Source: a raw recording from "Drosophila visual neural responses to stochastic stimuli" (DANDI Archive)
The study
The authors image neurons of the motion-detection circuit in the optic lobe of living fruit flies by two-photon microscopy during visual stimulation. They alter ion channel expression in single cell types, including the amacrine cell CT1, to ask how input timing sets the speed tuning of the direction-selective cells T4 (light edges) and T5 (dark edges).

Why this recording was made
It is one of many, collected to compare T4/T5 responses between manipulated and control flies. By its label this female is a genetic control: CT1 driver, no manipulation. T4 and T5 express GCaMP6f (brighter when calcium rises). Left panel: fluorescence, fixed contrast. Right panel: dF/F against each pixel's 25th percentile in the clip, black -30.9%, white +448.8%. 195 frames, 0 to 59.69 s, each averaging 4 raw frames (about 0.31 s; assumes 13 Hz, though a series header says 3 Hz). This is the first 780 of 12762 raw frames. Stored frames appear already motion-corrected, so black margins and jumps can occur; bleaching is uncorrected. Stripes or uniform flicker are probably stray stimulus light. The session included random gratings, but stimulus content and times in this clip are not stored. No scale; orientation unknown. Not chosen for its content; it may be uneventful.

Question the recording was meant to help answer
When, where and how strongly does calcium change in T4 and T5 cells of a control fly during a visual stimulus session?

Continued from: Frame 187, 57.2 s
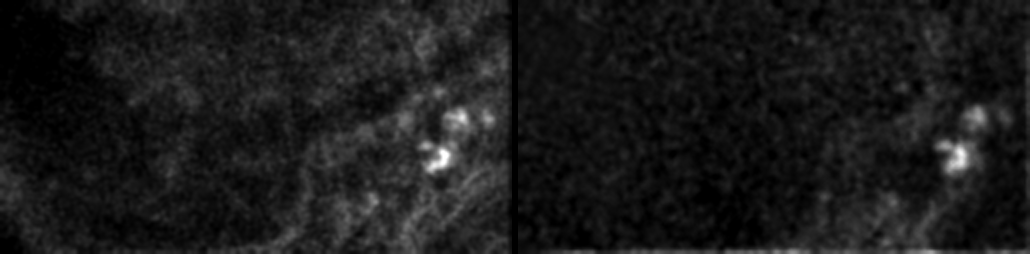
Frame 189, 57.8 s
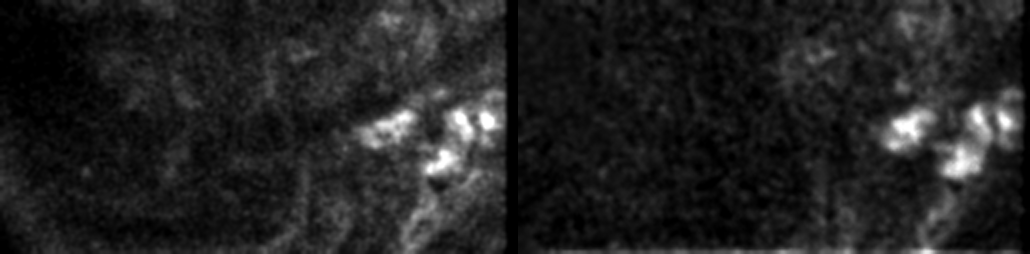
T4/T5 excitation builds by adding neurites rather than handing over: the lobed group stays strongly active and broadens while its neighbours join it. The rounded cluster and small spot near the field edge rise steadily through 57.5 s and are strong by 57.8 s. On the other side of the lobed group, a quiet stretch of neuropil shows a diffuse rise at 57.5 s, then resolves into a strongly active, coarse-lobed cluster. Weak patches also appear across the dark gap.

The order and the neurites are those of 8.3-9.2 s, down to the weak patches across the gap, so the circuit repeats a response it gave 48.6 s earlier. That makes self-generated activity unlikely and points to the same stimulus returning. The overlap suggests that several columns or differently tuned cells receive input almost together, from a wider feature or one whose responses outlast its passage.

The coarse-lobed cluster lies where dim neuropil was already visible, so calcium entry explains its several-fold rise better than arbors moving into view. The focal plane still shifts, however: a fibre beneath the lobed group opens into a loop, so its modest rise and the weak patches are less certain.

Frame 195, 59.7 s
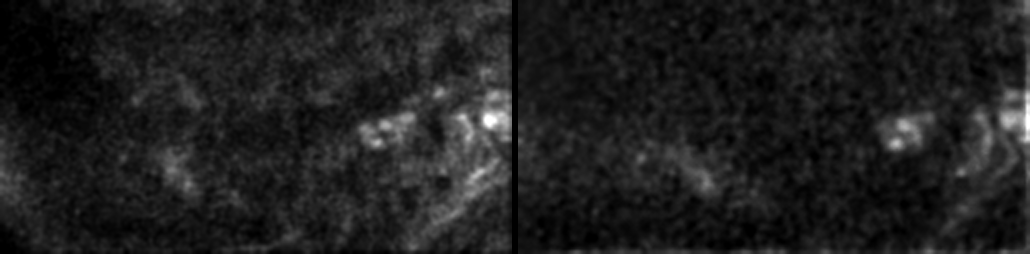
The jointly driven T4/T5 neurites near the field edge lose calcium at different rates, while weaker excitation arises in distant neuropil. The lobed group starts to dim after 58.2 s and is only a trace by 59.4 s. The coarse-lobed cluster peaks around 58.2-58.5 s and is still raised at 59.7 s. This gradual, overlapping decline contrasts with the quick handovers of the waves, so input to these cells probably wanes or persists at different strengths.

Across the dark gap, one of the weak patches strengthens until 58.8 s and fades by 59.7 s, so calcium entry is now likelier there than the focus shift I suspected at 57.8 s. At 59.4 s a thin process and spotted patch brighten far from the edge; by 59.7 s the process is quiet and an adjoining oblique patch is stronger. These are the streak and bent chain that opened the 11.1-12.3 s wave, again 48.6 s later and again as the coarse-lobed cluster fades. Another wave toward the tissue edge is therefore probably starting, although the clip ends before it can be followed.

Curved fibres sharpen where the lobed group was, so movement may hasten its apparent loss.

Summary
T4 and T5 cells compare inputs from neighbouring points in space that differ in timing and sign, so they respond selectively to moving light or dark edges; CT1 is thought to inhibit their dendrites column by column (PMC7069908, PMC8371135). In this control fly, most neurites stayed near resting calcium, while small groups were strongly excited in bouts that began about every 12.2 s.

After activity in the first seconds, perhaps the tail of an earlier bout, bouts began near 8.3, 20.9, 32.5, 44.9 and 56.5 s. Two contained a wave running toward the tissue edge through the same neurites (11.1-12.3 and 23.1-24.3 s). The next two contained a wave running the opposite way along a neighbouring strip (33.8-34.8 and 45.8-46.8 s). One compact arbor of bouton-like spots took part in all four of these bouts and stayed active from 36.3 to 41.5 s. The last bout repeated the one at 8.3-11.1 s, in the same neurites and order, 48.6 s later. Three other control flies were active at matching times, so a repeating stimulus sequence drives most of this activity.

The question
The movie answers this partly. When: calcium rose in bouts at a 12.2 s spacing, each lasting roughly 3-10 s, with rest between, as at 5.2-7.7, 28.0-31.1 and 51.5-56.0 s; the spatial pattern returned after four such intervals. Where: in compact clusters, thin processes, occasional bands and two neighbouring strips used by waves of opposite heading, with much of the population quiet. How strongly: from barely above noise to the top of the display, near 450%, reached not only at 46.5-46.8 s but also at about 9-10, 11-12, 22-24, 37-41 and 58 s; larger peaks are clipped.

The regular timing ties responses to a stimulus schedule, but without its content, layer identity or separate T4 and T5 labels, they cannot be assigned to a direction, contrast or speed. Focus shifts limit the weaker changes, and absolute times rest on the assumed 13 Hz. One control fly says nothing about the effect of manipulating CT1.

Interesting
1. Waves ran toward the tissue edge along one strip and away from it along another. Edges moving in opposite directions, exciting lobula plate layers of opposite preference, could explain this, since neurites in each layer share one preferred direction (PMC5582866). I am confident of the reversal and the separate strips, less so of the layers. Edges in four directions with a layer marker would test it.

2. The response to one bout recurred almost exactly 48.6 s later (frame-by-frame spatial correlation about 0.7-0.9), after three bouts with different patterns. A cycle of four stimuli, perhaps four directions, would do this; a spontaneous rhythm would not be expected to match other flies. I am confident of the repeat and of a visual cause, not of what was shown. The stimulus log, or recording in darkness, would settle it.

3. One arbor fired in four successive bouts and once held calcium for over five seconds, while wave groups cleared within two or three frames. Persistent excitation, such as from Tm9 onto T5, or slow calcium removal could explain the plateau. I am confident that the arbor recurs, but not of the cause. Flashes of varied duration, with voltage and input-cell imaging and sparse labelling, would test it.

